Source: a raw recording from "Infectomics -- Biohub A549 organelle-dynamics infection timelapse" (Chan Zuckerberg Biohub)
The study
Live human lung adenocarcinoma cells (A549) carrying fluorescent organelle reporters are filmed in 3D on Mantis, a correlative label-free and light-sheet microscope, uninfected or infected with Zika or dengue virus. With this marker the record lists uninfected controls (8 fields) and dengue (8 fields).

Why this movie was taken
It is one field of many in a collection following organelles during infection; it was not chosen for what it shows. Cells in well B2 received dengue virus at MOI 5. Top: fluorescence, green = TOMM20 (mitochondria). A viral sensor (magenta) is listed, but this well shows only background there, so its cells appear to lack it; no channel reports which cells are infected. Bottom: label-free phase of the same field, one plane. 125 frames, 10 min apart, from 4 h to 24.67 h after infection (taking the archive's 'hours post perturbation' as the first frame); 0.185 µm per pixel. Fluorescence is a projection that may not span the full cell depth, at gamma 0.7 and fixed contrast; the brightest parts can saturate. Bleaching, drift and focus are uncorrected. Other fields of this well may overlap this one.

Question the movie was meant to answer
Do the distribution, shape or brightness of mitochondria, or the form and behaviour of the cells, change over this period after dengue virus is added, and do such changes differ from uninfected controls?

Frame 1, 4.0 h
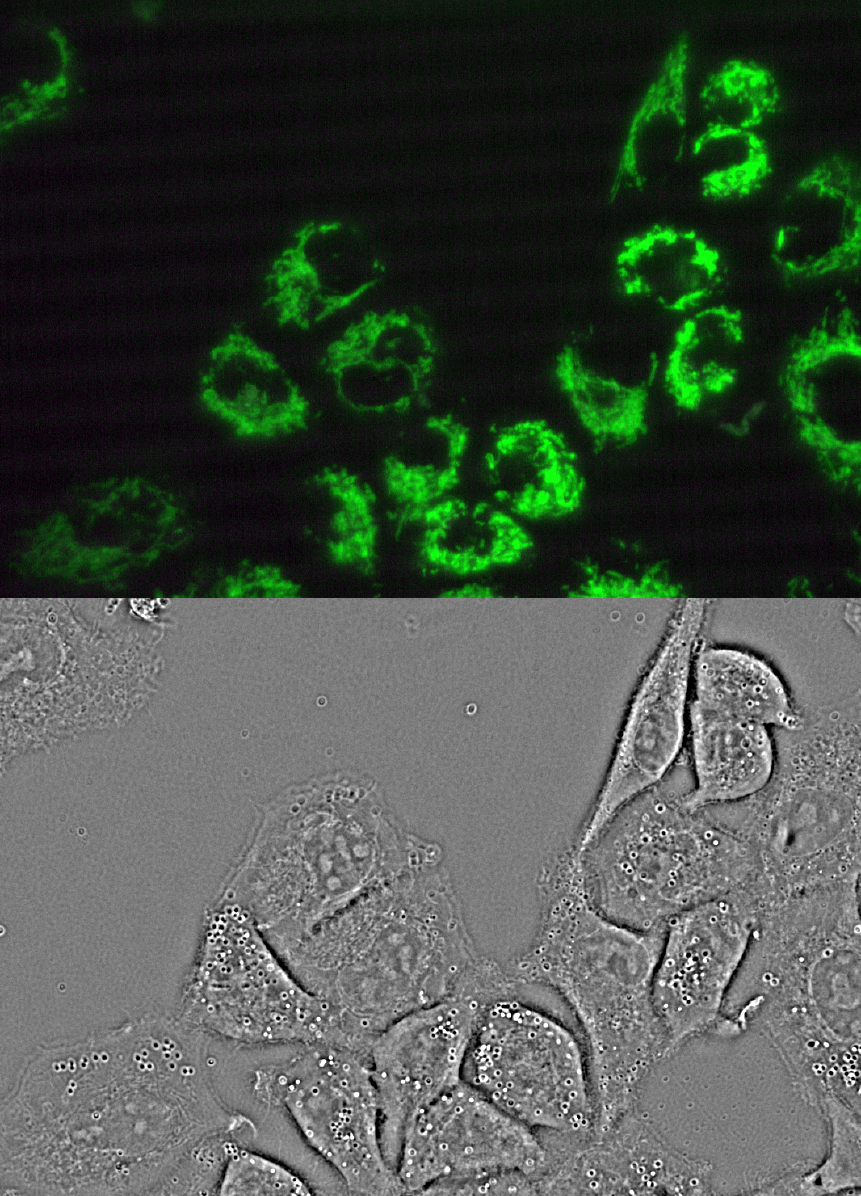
These A549 cells, an epithelial line derived from lung adenocarcinoma, carry TOMM20, a receptor of the outer-membrane import complex, as a marker of their mitochondria. Mitochondria make ATP, buffer calcium and carry MAVS, the adaptor that relays RIG-I's detection of viral RNA into interferon signalling. They move along microtubules and constantly fuse and divide. Dengue virus enters by endocytosis and replicates its RNA on remodelled ER membranes. In other work its protease NS2B3 cleaves mitofusins and impairs fusion in A549 cells (PMC4696832), while NS4B promotes mitochondrial elongation by restraining DRP1 (reviewed in PMC6963221), so infection could push the network either way.

At 4 h, entry and first translation are probably under way, but nothing here identifies an infected cell. The cells look healthy: they are attached in a loose island bordering open substrate, with thin spread margins and intact nuclei containing clear nucleoli. Their mitochondria crowd around the nucleus, often more to one side, and leave the outer cytoplasm sparse. Flat cells show separable filaments, whereas compact cells show brighter, clumped TOMM20, probably in part because thicker cells stack more mitochondria into the projection; expression may also differ. Many cells hold round refractile vesicles, possibly lipid droplets or endolysosomes. This variety precedes any visible viral effect and is the baseline for later change.

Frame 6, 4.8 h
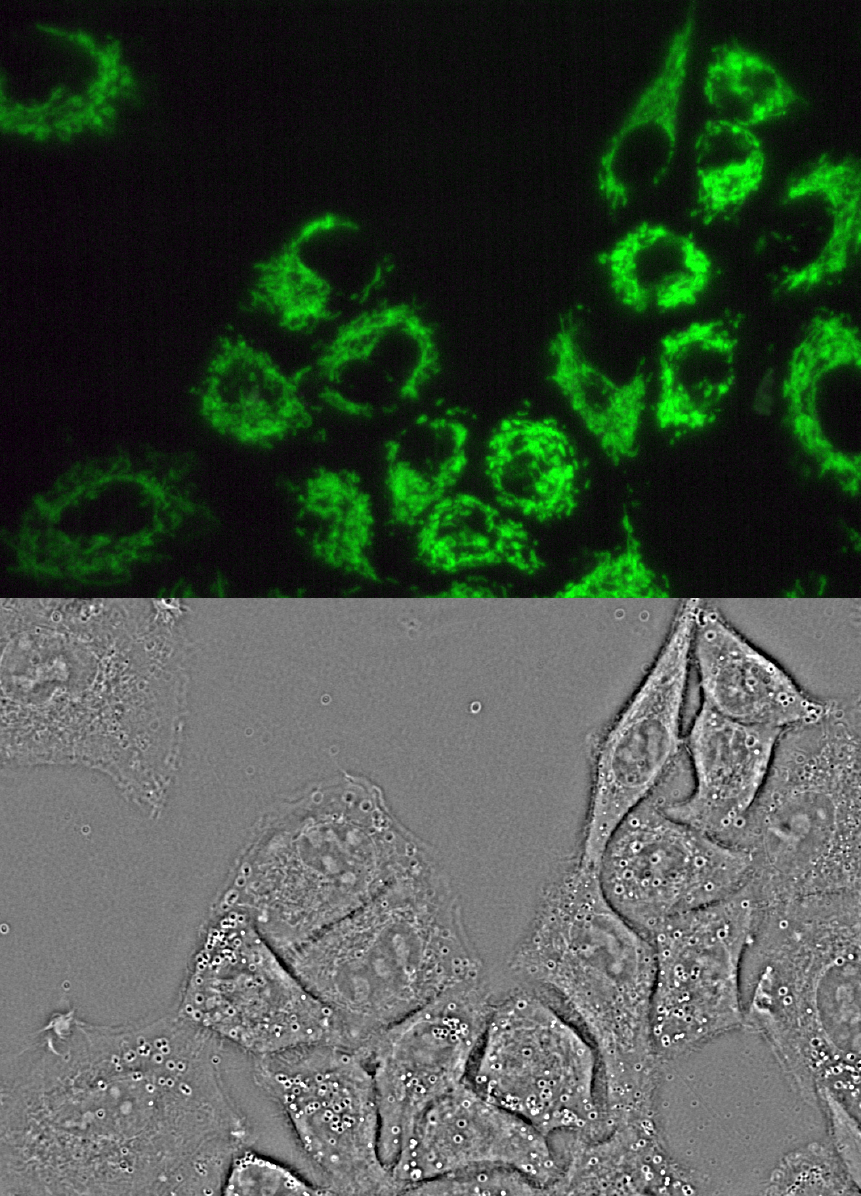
The cells are spreading and migrating, with their mitochondria rearranging along with them. The cell at the far upper edge of the open substrate advances steadily: its broad, thin margin moves out, and its nucleus and a crescent of mitochondria follow. Actin-driven protrusion probably pulls the front forward while microtubule motors and nuclear movement carry the organelles along. The adjoining compact pair beside the spindle-shaped cell flattens from rounded to angular outlines; they may be recent daughters respreading, although no division was seen.

In several compact cells, TOMM20 changes from coarse clumps to more separable short filaments. Spreading may thin the layer of mitochondria, but the depth captured also seems to shift, because flat cells that barely move gain TOMM20 over the same frames, so this is not evidence of fission or fusion. A cell at the lower edge extends a narrow strand of mitochondria toward its periphery, consistent with microtubule transport.

No cell visibly dies or collapses its network. Ordinary motility accounts for these changes, without implying a dengue effect.

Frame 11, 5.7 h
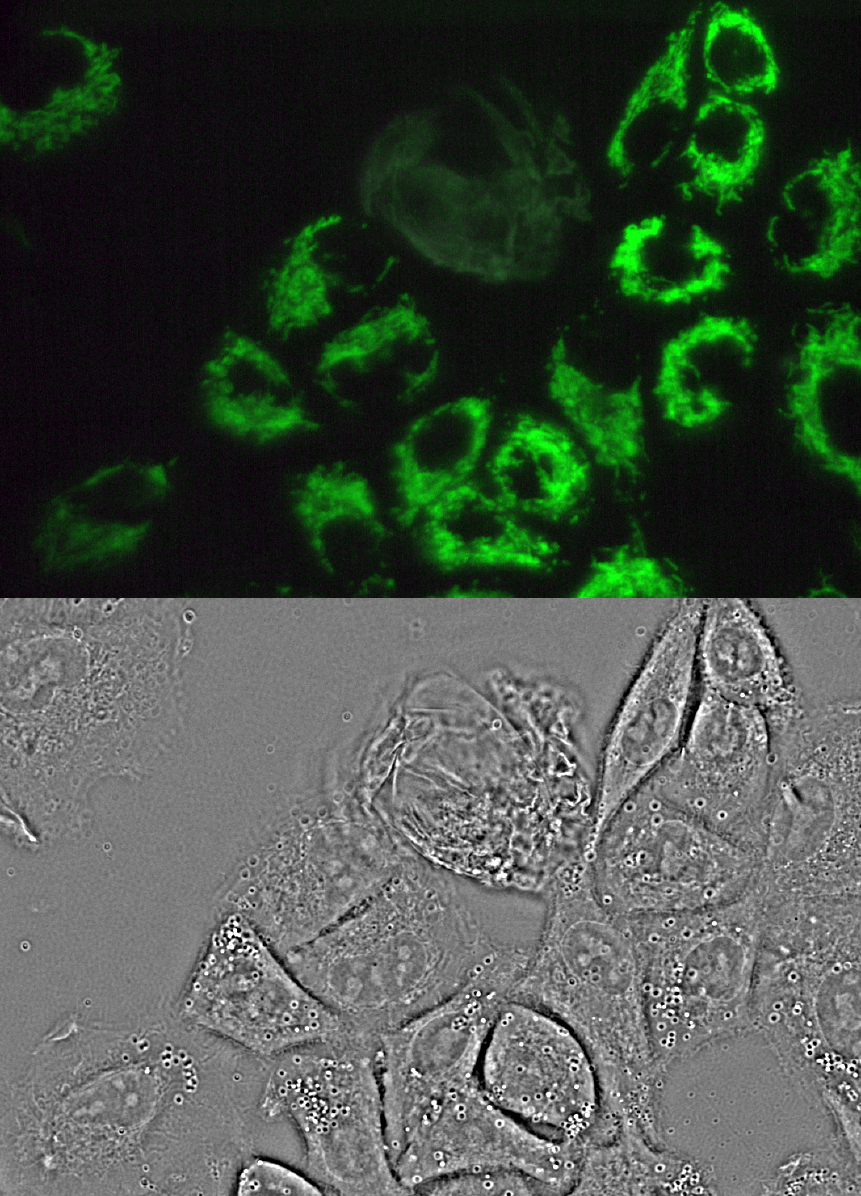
Several compact cells keep flattening against the substrate, and their mitochondria are rearranging around the nucleus. In the pair beside the spindle-shaped cell, packed TOMM20 opens into rims around clearer nuclei. In two cells just below, near-complete rings become crescents, one of them by 5.2 h, while phase shows broader bodies and softer borders. Thinning cytoplasm, nuclear shifts and microtubule transport probably combine here. The flat cell at the lower left seems to lose its peripheral mitochondria, but its margin stays spread and its TOMM20 drops and returns from one frame to the next, being about 40% lower at 5.7 h than at 4.8 h. Thin cytoplasm probably slips out of the projected depth, so this is not contraction or loss.

A large wrinkled mass drifts in over the open substrate by 5.2 h and lies over the edge of the island at 5.7 h. It shows no recognisable nucleus or mitochondria, only faint, diffuse signal, probably autofluorescence from debris or a dead-cell remnant shed elsewhere. It is therefore not evidence that a cell here died.

Mitochondria look smoother at 5.7 h, but focus also softens, so fusion cannot be inferred. Nothing yet points to dengue.

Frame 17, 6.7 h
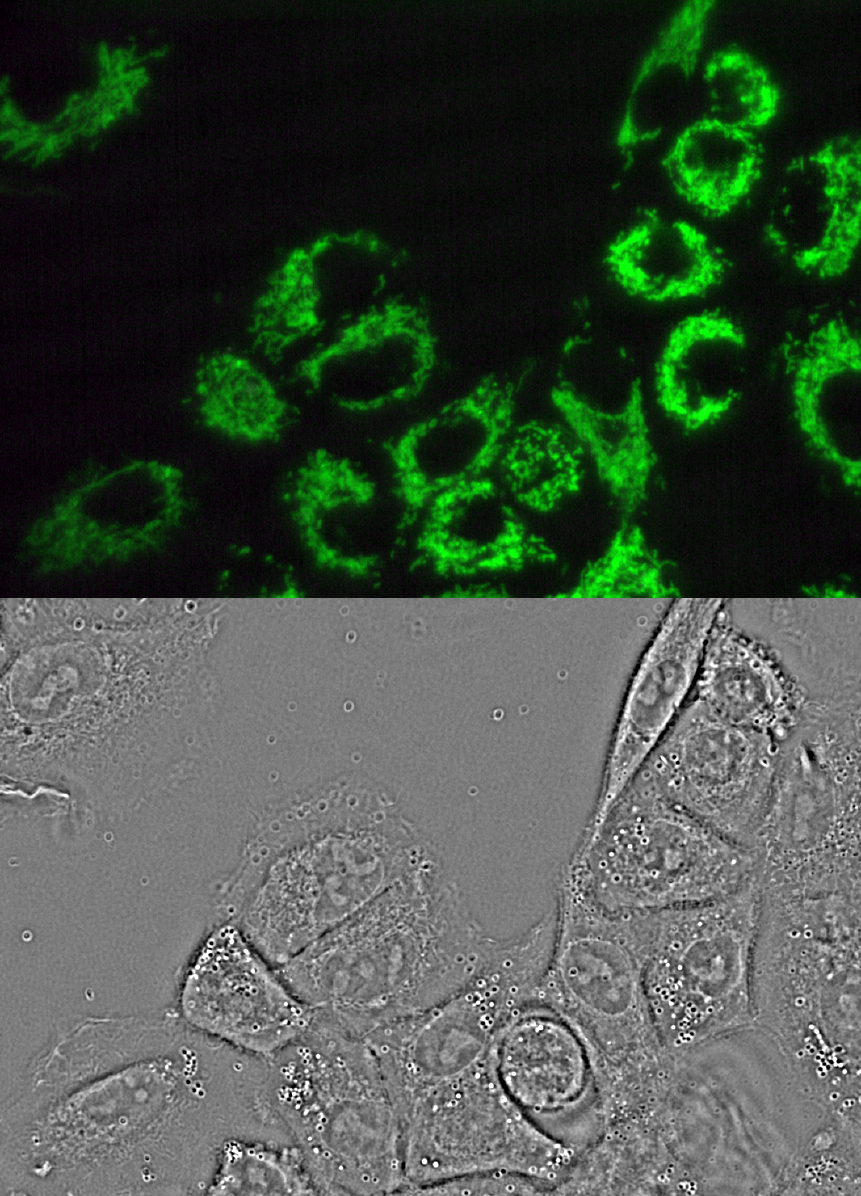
A cell in the lower part of the island rounds up, probably to enter mitosis. Its sharp-edged body shrinks to a circle between 6.2 and 6.7 h, while its mitochondria change from a thick ring to short pieces and then scatter across the former nuclear area. Neighbours keep more connected filaments, so focus alone does not explain this. In mitosis generally, CDK1 activates DRP1 to divide mitochondria as adhesions loosen and cortical tension rises. No chromosome plate is resolved, so detachment or early death remains possible. Its dimmer TOMM20 may reflect the cell rising out of the projected depth.

Elsewhere, the upper-edge cell keeps advancing, and the paired cells bordering the gap extend a thin margin. The vesicle-rich angular cell beside them contracts, and its mitochondria now overlie its nucleus. The wrinkled mass slides on across the island and leaves the cells beneath it intact, with their mitochondria unchanged, so its contact does no visible harm. Nothing here is specific to dengue.

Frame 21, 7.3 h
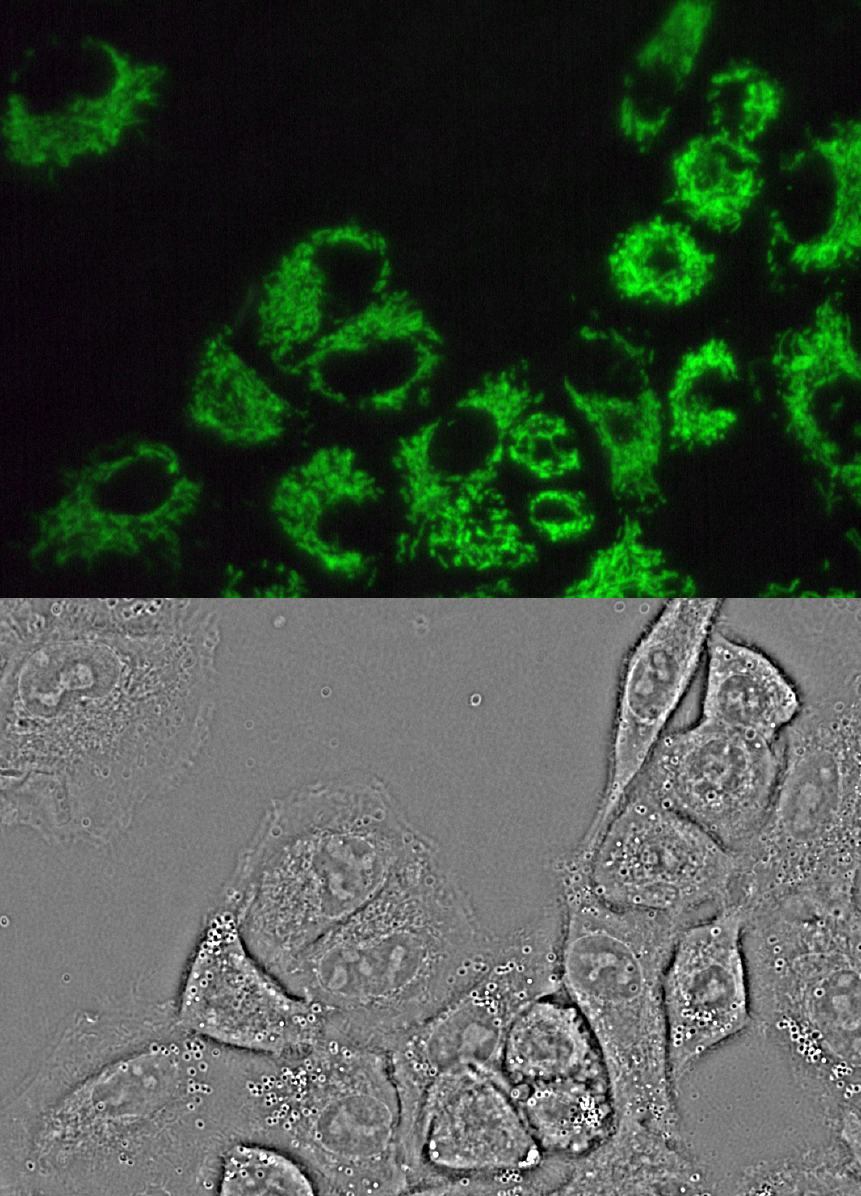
The rounded cell was in mitosis, which settles the doubt I raised about detachment or death. Between 6.7 and 6.8 h it splits into two daughters, each inheriting a share of the scattered mitochondria. By 7.0 h two round bodies lie together, and by 7.3 h their outlines roughen as they begin to flatten. TOMM20 now rings a clear centre in each, probably a reforming nucleus, and the short pieces look more continuous, as expected if fusion resumes after division.

The adjoining cell may be next: it draws in from a broad polygon to a sharp-edged triangle by 7.3 h, while its mitochondrial ring becomes short pieces strewn across the former nuclear area. Its neighbours keep connected filaments, so this probably reflects mitotic entry, though no chromosomes are resolved.

The compact cell beyond the spread neighbour contracts into a diamond but keeps its nucleus and mitochondrial crescent, so it looks motile, not mitotic. Cells added to dengue virus are still cycling; whether these are infected is unknown.

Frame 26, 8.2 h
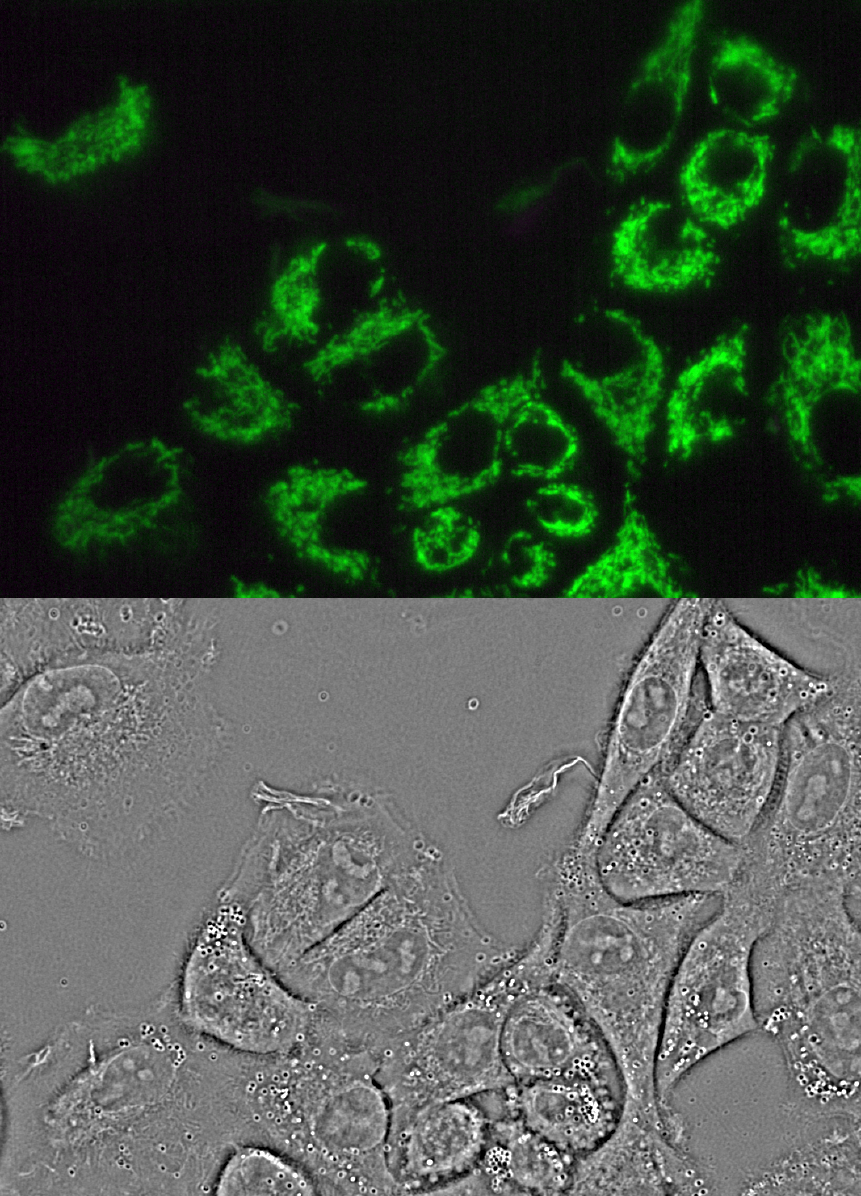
The second cell has now divided, confirming that its shrinking to a triangle was mitotic entry. It is a smooth circle at 7.5 and 7.7 h, and by 7.8 h two bodies lie side by side, about an hour after its neighbour split. Each daughter inherits short mitochondrial pieces, and by 8.2 h these encircle clearer centres, probably reforming nuclei. One daughter shows less TOMM20, but it may sit partly outside the projected depth, so unequal inheritance is not established.

The older daughters are re-entering interphase: their nuclei enlarge and their mitochondria form more continuous rims, although they remain compact.

The diamond-shaped cell elongates, its mitochondria stretching along its axis, which supports motility. The upper-edge cell gathers its mitochondria into a dense band ahead of its nucleus, probably through microtubule transport. Filaments look crisper across the field, so sharper focus may exaggerate these changes. No living cell visibly degenerates, and nothing here distinguishes dengue from normal cycling.

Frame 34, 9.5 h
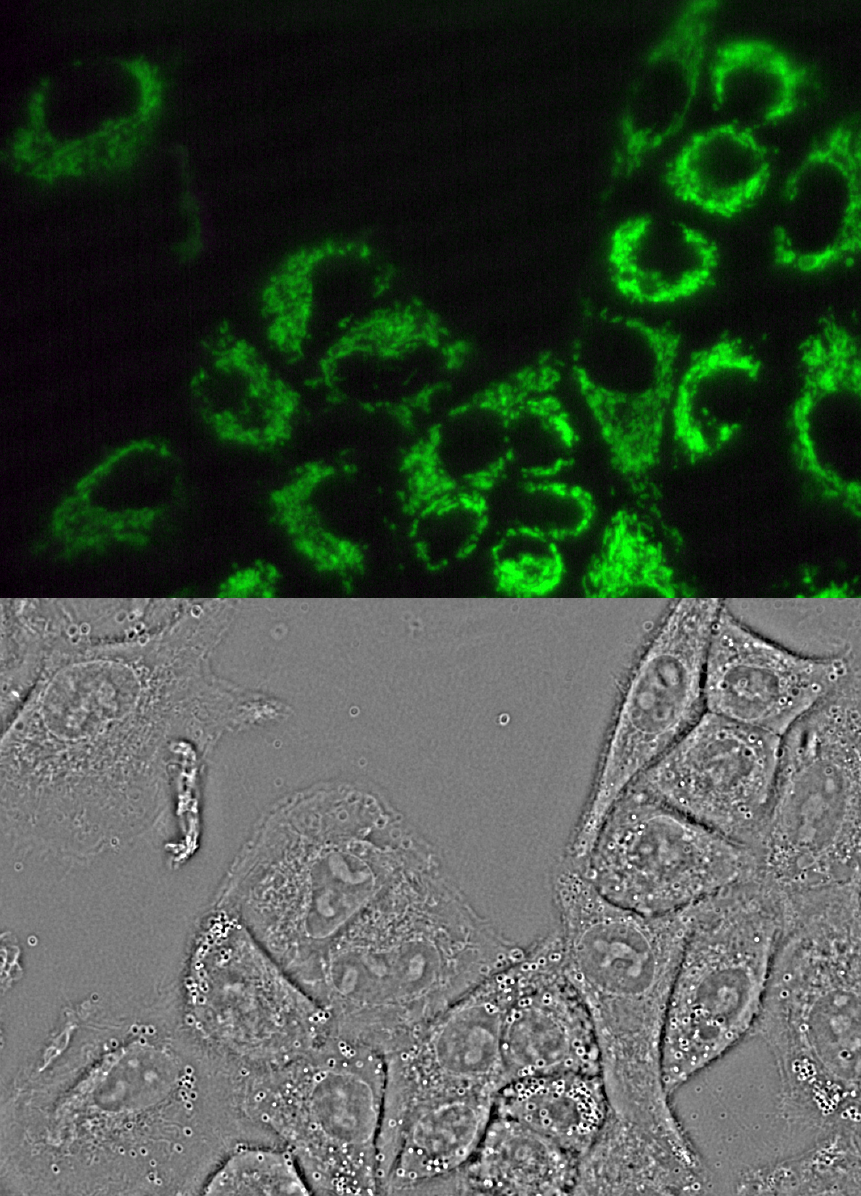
The daughter cells continue settling into interphase, enlarging and pressing against one another as their rounded bodies become polygonal. One loses its ring form as its mitochondria gather along one side of the nucleus. The daughter that looked poor in TOMM20 brightens by 8.7 h and carries a dense basket around its nucleus by 9.5 h. Such quick recovery favours mitochondria returning to the projected depth over new biogenesis, weakening the case for unequal inheritance.

The vesicle-rich angular cell flattens, reversing its contraction, and its mitochondria reopen around the nucleus. The upper-edge cell redistributes its band into a near-ring and sends a narrow protrusion over open substrate from 9.3 h. Where a flat cell meets the lower-edge cell, a strand of aligned filaments becomes scattered short pieces after 8.7 h; retraction, transport or local fission could explain this.

Softer focus makes the networks look smoother by 9.5 h. No living cell visibly degenerates, and no dengue-specific change is evident.

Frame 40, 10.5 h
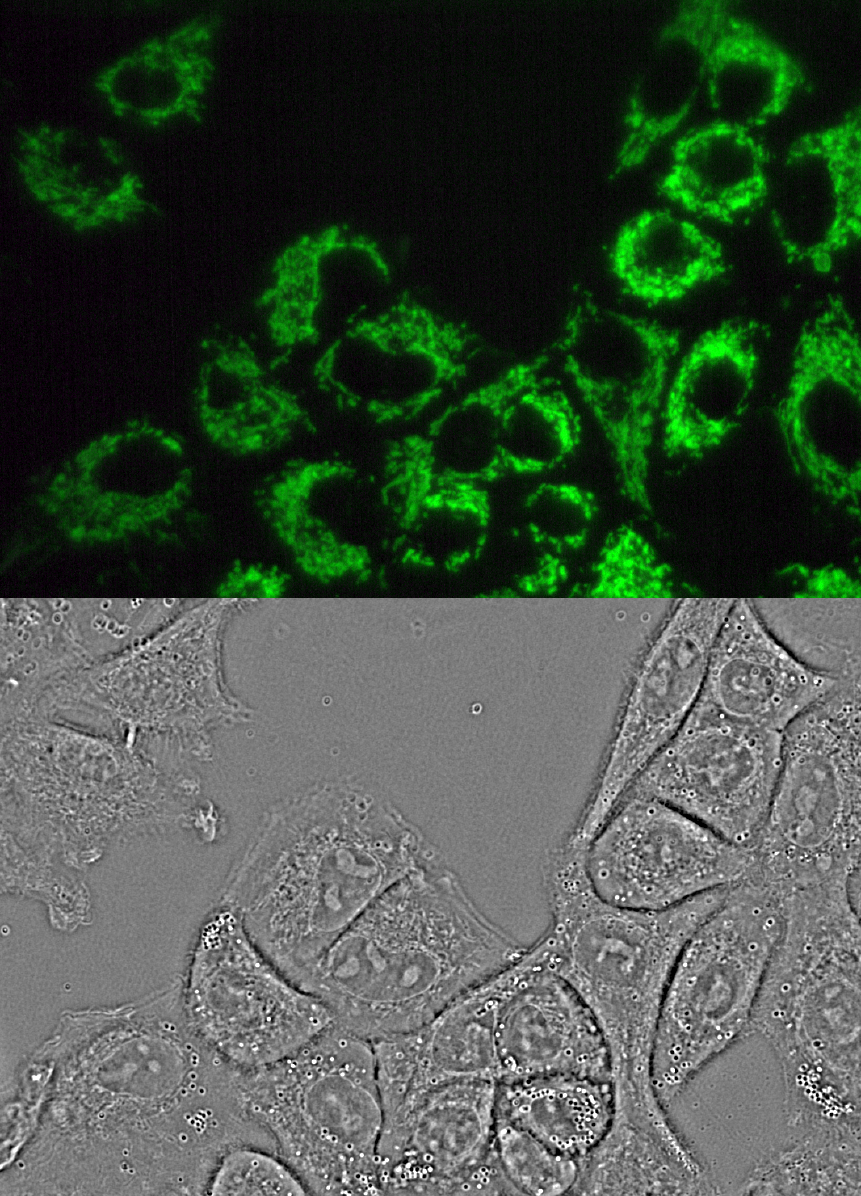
The advancing cell at the upper edge stops migrating and divides, the third division in this field. By 9.8 h its mitochondrial near-ring breaks into short pieces across the former nuclear area. By 10.0 h the cell has withdrawn its thin margin and rounded up, and at 10.2 h fine fibres radiate from it, probably retraction fibres still holding the substrate. By 10.3 h two daughters, each with mitochondria, are already angular. A bright thread between them at 10.5 h is probably the midbody. They spread far faster than the earlier daughters, perhaps because those fibres and open substrate guide re-adhesion, whereas the others were crowded.

The diamond-shaped cell and a compact cell above it extend their mitochondrial crescents into rings around their nuclei, consistent with transport or nuclear movement. In a cell at the right edge, TOMM20 outlines a small hollow ring for most of the hour, possibly a swollen or looped mitochondrion; one such structure does not indicate infection. Sharper focus makes filaments look more separate, so no dengue effect can be inferred.

